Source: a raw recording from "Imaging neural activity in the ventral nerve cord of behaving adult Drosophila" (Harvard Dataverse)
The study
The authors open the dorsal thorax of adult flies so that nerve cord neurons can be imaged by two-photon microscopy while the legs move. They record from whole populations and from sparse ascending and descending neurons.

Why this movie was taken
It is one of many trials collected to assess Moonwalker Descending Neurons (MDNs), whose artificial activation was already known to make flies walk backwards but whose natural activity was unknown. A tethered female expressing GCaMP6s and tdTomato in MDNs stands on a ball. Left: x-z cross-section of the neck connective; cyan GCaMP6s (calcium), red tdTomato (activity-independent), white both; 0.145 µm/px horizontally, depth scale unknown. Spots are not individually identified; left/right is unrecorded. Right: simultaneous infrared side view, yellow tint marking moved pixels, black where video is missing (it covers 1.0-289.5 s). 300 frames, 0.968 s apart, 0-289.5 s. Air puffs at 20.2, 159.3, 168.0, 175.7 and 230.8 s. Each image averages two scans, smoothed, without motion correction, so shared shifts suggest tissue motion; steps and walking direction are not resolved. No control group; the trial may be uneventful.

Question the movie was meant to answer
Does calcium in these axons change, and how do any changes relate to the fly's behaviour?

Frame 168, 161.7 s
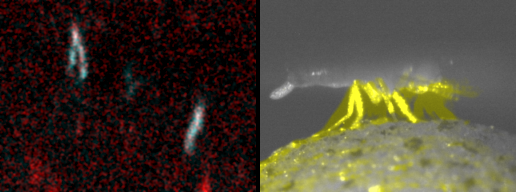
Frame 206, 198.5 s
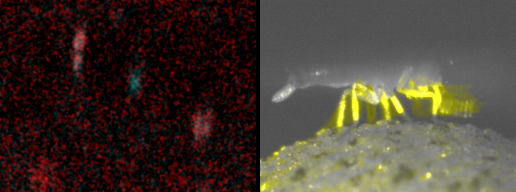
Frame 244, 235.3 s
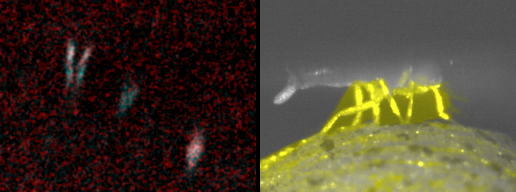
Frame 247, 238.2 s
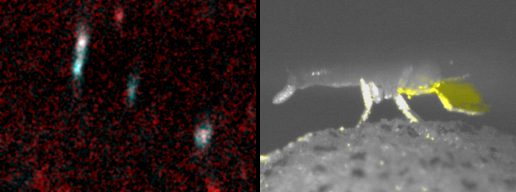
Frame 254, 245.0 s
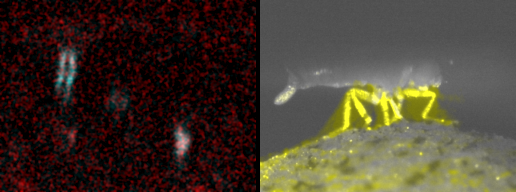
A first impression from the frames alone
MDN calcium rises or is held while the fly stands still. Seen: at 140.4 s and from 264 s on, GCaMP6s rises in both outer groups while the ball is nearly or fully still and the visible legs are planted. It is held through 238-244 s. tdTomato changes less and the middle profile does not follow. Elsewhere in the trial the signal halves in about 3 s, so leftover calcium alone should fade. Established: artificial MDN activation makes flies walk backwards, so activity without stepping is unexpected. Inference: the command may be subthreshold, gated downstream in the nerve cord, tied to a halt or posture state, or preparatory. Counterexamples: the fly is still with low or falling signal at 82.3 s (only the front legs sweep) and at 229.5 s.

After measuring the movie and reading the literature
Backward-walking neurons stay active in some motionless pauses
In five of ten motionless pauses (two of three flies), nerve fibres known for making flies walk backwards kept a raised calcium signal for three to eight seconds, while in the other five the signal was ordinary, low or fading.

What cannot be tested comes first: spikes, leg force, walking direction just before a halt, and whether MDN activity causes or holds a halt. What follows concerns calcium only.

Moonwalker descending neurons (MDNs) make flies walk backwards when switched on, and the source paper found their natural events precede brief backward walking. Here the calcium signal is also raised in 5 of 10 motionless runs, from two of three flies.

In the main movie, 3 of 4 runs qualify. At 140 s the GCaMP/tdTomato ratio goes from 0.62 to 1.54 of the trial median and stays there while the ball is motionless. At 264-272 s it climbs as the ball slows, peaks about two seconds into stillness, then wanes; at 240-243 s it is held. The rises at 139 and 264 s begin before full stillness, and the first frames of the 238-244 s bout contain front-leg sweeping, so 'rises during stillness' should read 'rises around the stop and is then held for seconds'.

Fly 1 gives the clearest cases: two standstills with plateaus of about 3.0 and 2.4 times the median, flat or rising for 7-8 s. The same fly's signal decays with a time constant near 2.2 s during its opening rest. All five bouts exceed passive decay even at 4 s, so continued firing is the natural inference. Averaging two displaced scans could add 6-13%, but tdTomato corrected for GCaMP-correlated signal is flat in all five.

Much speaks against a general rule. Fly 1's rest, both fly 2 stops, the same fly's next trial and the 34.8 s stop are not held, and the signal falls to 0.81 in a two-frame stop at 229 s. Only 6 of 9 runs rise above their prior level. Walking reaches similar levels in 33 of 243, 45 of 251 and 30 of 219 windows of the main movie. The pooled shift test gives p = 0.038, or 0.051 at a stricter threshold; it is below 0.001 only after dropping fly 1's opening rest, a post hoc choice.

The function is open. A hold or brake role fits related work: MDN stops forward crawling in larvae, its partner Pair1 makes adults pause, and activating MDNs lacking Inx8 yields pausing. Leftover calcium from a backward step could explain the onsets; unseen pushing or preparation to move could accompany the plateaus.

The nearest paper is the source itself; its text, as read, does not describe held activity in stops, though its unseen example traces might. Six literature searches found no such report. (An earlier draft said eight, and gave the GCaMP change as 2-3 fold; it is 1.3-2.9.) The dataset's 30 frames-per-second video and ball velocities would allow the decisive check of ball direction before each halt.

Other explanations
1. Leftover calcium from a brief backward step at the stop (about 25% as full account; likely part of the onset). For: rises begin before full stillness; paper links MDN events to brief backward walking; both fly 2 stops decay; the slowest ball-still decay is tau 4.8 s. Against: five bouts exceed tau 4 s decay. Weakest case against it: 264-272 s, which wanes.
2. Image artefact (about 5%). Averaging two displaced scans dims moving frames: integrated tdTomato is 6-13% higher when still, so part of the rise can be this. Bleed-corrected red is flat in all five bouts, and low-ratio still runs exist.
3. Isometric pushing or small leg forces unseen by the side camera (about 25%, compatible with continued firing). Legs are splayed in fly 1's held bouts, tucked in its rest. Not testable here.
4. Preparation to move or reverse (about 15%, also compatible). Signal is still high when fly 1 moves again; direction is unresolved.
5. Chance overlap of slow calcium swings with stops (about 15%). Per-movie circular-shift log-ratio p = 0.04, 0.89, 0.05, 0.11; pooled p = 0.038, or 0.051 at a stricter threshold. Dropping fly 1's opening rest gives p<0.001, but that exclusion is post hoc.

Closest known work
Nearest: PMC6197219 (opened, source): same recordings, MDN activity tied to brief backward walking. Left as new: signal held for seconds in 5 of 10 motionless runs.
PMC13001486 (opened in part, preprint): optogenetic MDN activation in Inx8-knockdown flies gives pausing. Differs: artificial drive in mutants.
PMC8298091 (opened, passages): adult Pair1, an MDN partner, arrests forward walking when activated. Differs: no natural MDN recording in the passages read.
PMC6097840 (opened, passages): MDN activates backward and halts forward crawling. Differs: larva.
PMC11446846 (opened, passages): halting neurons; MDN used as a 'walk' neuron for co-activation.
PMC9605690 (opened, passages): descending population imaging, very few cells encode resting; backward walking not analysed as too scarce.
PMC7710706 (opened, passages): MDN's leg-circuit targets under optogenetic drive.
PMC6135764 (search abstract only): DNp09 drives running and freezing depending on state.

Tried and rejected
- 'Calcium is higher whenever the fly is still': rejected; 5 of 10 runs not held. Counting all ball-still periods, including front-leg sweeping, 11 of 19 rise and 10 of 20 meet the held criterion.
- 'Stillness has uniquely high calcium': rejected for the main movie (33/243, 45/251, 30/219 moving windows as high); in fly 1, 12/221 and 4/215.
- Fixed-box ratio: noisy tdTomato, replaced by a motion-following mask.
- Scan blur, depth or bleed as sole cause: not supported.
- Passive decay: rejected at tau 4 s for five held bouts; not rejected for both fly 2 stops or the 1622 stop.
- Ball slip: 265-272 s displacement mostly <0.8 px, one 2 px estimate.
- Not possible: walking direction before stops (one snapshot per 0.97 s), leg force, spikes, motion-corrected volumes, MDN silencing.

